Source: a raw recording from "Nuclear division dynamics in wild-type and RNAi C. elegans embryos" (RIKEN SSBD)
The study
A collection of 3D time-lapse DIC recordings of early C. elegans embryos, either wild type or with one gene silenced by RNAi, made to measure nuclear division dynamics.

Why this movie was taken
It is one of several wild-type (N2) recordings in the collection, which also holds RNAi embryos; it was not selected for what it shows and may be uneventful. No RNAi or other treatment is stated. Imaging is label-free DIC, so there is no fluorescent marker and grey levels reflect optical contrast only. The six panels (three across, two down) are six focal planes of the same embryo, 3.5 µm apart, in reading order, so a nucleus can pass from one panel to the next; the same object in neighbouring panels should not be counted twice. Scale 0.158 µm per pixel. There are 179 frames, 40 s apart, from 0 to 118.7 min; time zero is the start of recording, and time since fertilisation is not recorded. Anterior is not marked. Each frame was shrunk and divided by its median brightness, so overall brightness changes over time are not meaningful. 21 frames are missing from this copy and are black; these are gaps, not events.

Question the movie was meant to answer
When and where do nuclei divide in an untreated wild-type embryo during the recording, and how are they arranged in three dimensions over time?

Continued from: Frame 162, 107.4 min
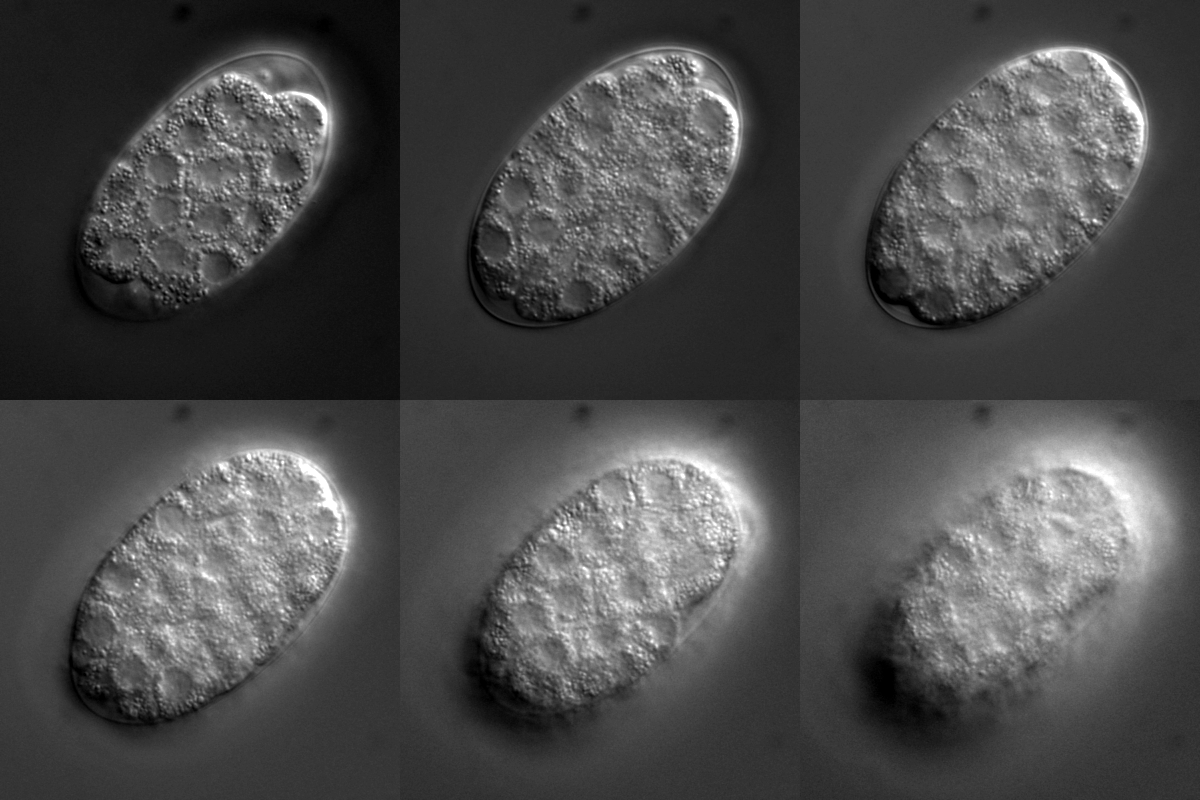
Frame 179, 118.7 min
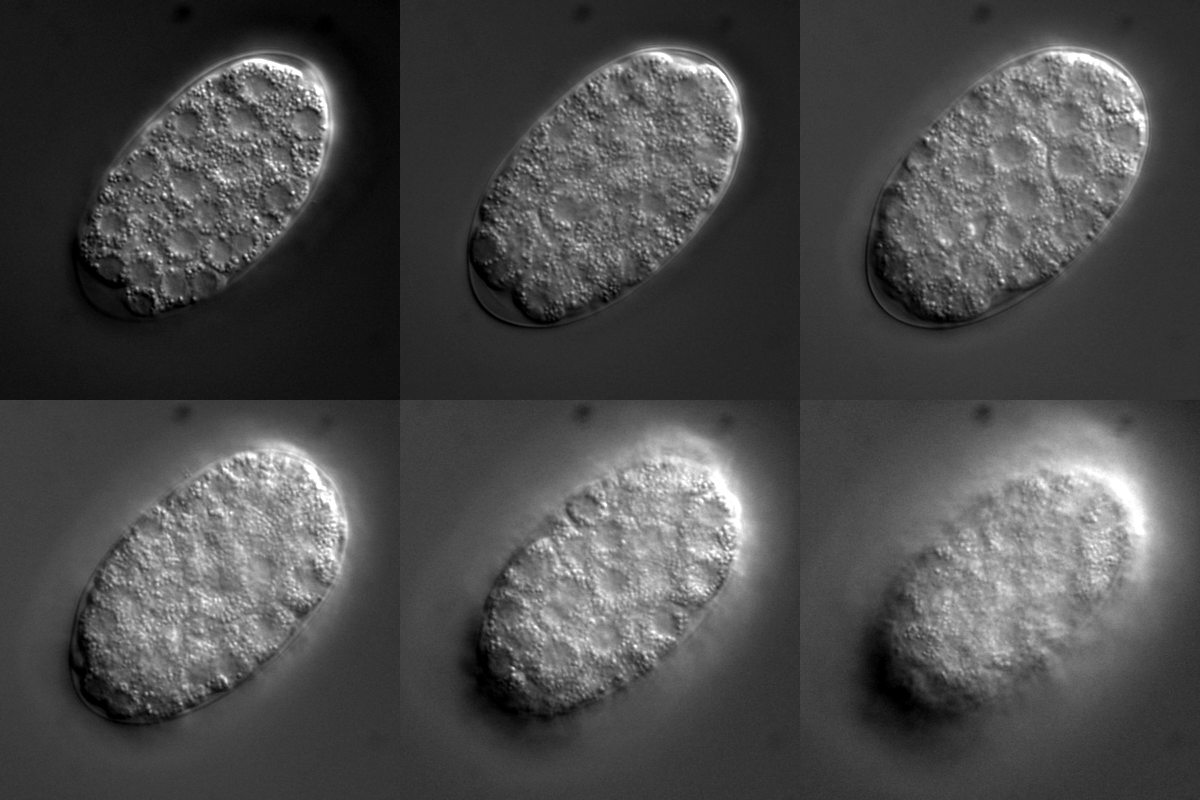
The AB cells go through their next near-synchronous mitosis, the 32-to-64 round, as the last of the ventral cleft seals. Large nuclei are still intact at 109.4 min, fade in the second plane by 111.4 min and are largely gone across the left face at 113.4 min, when the cell surfaces look scalloped, probably from mitotic rounding. More numerous, smaller nuclei have re-formed by 116.7 min and are crisp at 118.7 min, as each division splits cytoplasm without growth. This cycle took roughly 26–30 min, so slowing continues.

Several larger nuclei become distinct inside the embryo, in the third plane. They probably belong to non-AB cells, perhaps internalised E or MS descendants, but I cannot trace them.

The posterior notch narrows and the surface refills the shell by 116.7 min. A nucleus is still visible in that posterior lobe at 111.4 and 113.4 min, so its rounding need not have been premitotic. Neighbours probably spread over the gap. The ventral notch is gone by 113.4 min, supporting sealing.

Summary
This zygote cleaves inside a rigid shell with no visible growth, and lineage-specific timing and crowding shape the cell arrangement. The first mitosis began near 0–1.3 min and its furrow was visible at 3.3 min and complete by 5.3 min, leaving a larger AB and smaller P1. AB lost its nuclear outline around 14–15 min and P1 by 16.7 min, giving four cells by 19.3 min. ABa and ABp entered mitosis near 28 min, EMS at 31.3–32.7 min and P2 around 35–36 min, making eight cells by about 38–39 min.

Later AB rounds began near 43, 60, 83–87 and 111–113 min, remaining nearly synchronous while slowing. MS and E entered near 50 min, C near 55 min, P3 near 61 min, MS's daughters near 70 min and C's near 79 min. Ea and Ep did not divide then: from about 72 min, at 26 cells by lineage, their nuclei moved 4.5–6 µm inward by 91 min and lost their outlines only at 93–95 min. A ventral cleft opened from about 80 min, was widest around 94 min and closed by about 113 min, so this is probably gastrulation. In other embryos PAR polarity sets the early asymmetry, and Notch and Wnt contacts specify fates; DIC shows none of these molecules.

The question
The movie answers this partly: clearly to about 15 cells, for most non-AB cells to about 26, and only for groups of AB cells afterward. P1 divides along the long axis (16.7–19.3 min), while AB's division skews inside the shell. ABa divides through depth with an anterior–posterior tilt (30.0–30.7 min), ABp probably left–right, EMS anterior–posterior (34.0 min) and P2 dorsal to posterior-ventral (36.7–38.0 min). P3 cleaves at about 63 min into probable D and P4. Nuclei form a rhombus in the 24.0 min frame and occupy different depths by 38.0 min. At 118.7 min, many small nuclei line the left face and larger ones lie inside. Missing frames, blurred deep planes and unmarked anterior limit lineage tracing, and late identities rest on position.

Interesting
1. At 29.3 min EMS's nucleus sank about 5 µm while P2's rose about 3.5 µm. P2's shift largely reversed by 30.7 min, but EMS's did not. Elongating AB cells may push neighbours within the shell. I am moderately confident, since embryo roll could contribute. Track membranes and histones, then remove the shell or block AB anaphase elongation.

2. AB intervals lengthened from about 14 min to 15, 17, 24 and 27 min as nuclei became smaller. The slowing is secure despite gaps; its cause is not shown here. In other embryos AB cycle length follows a power law of cell volume, also in embryos about twice and half the normal cell volume, and the time is added outside mitosis (PMC4309120). A PCNA reporter would show whether replication itself slows.

3. The E cells moved inward before dividing, and the rounded cell that bulged into the cleft around 94 min is probably P4, which slid about 5 µm forward along the ventral side with an intact nucleus. Its rounding is therefore probably not mitotic. It could be actively covering the endoderm, as P4 does in other embryos (PMC3583717), or be drawn forward as the E cells leave. I am confident of the inward movement, moderately so of P4's identity, and the cause is a guess. Combine P-granule and myosin reporters with lineage tracing, and ablate the E cells' cortex while watching P4.

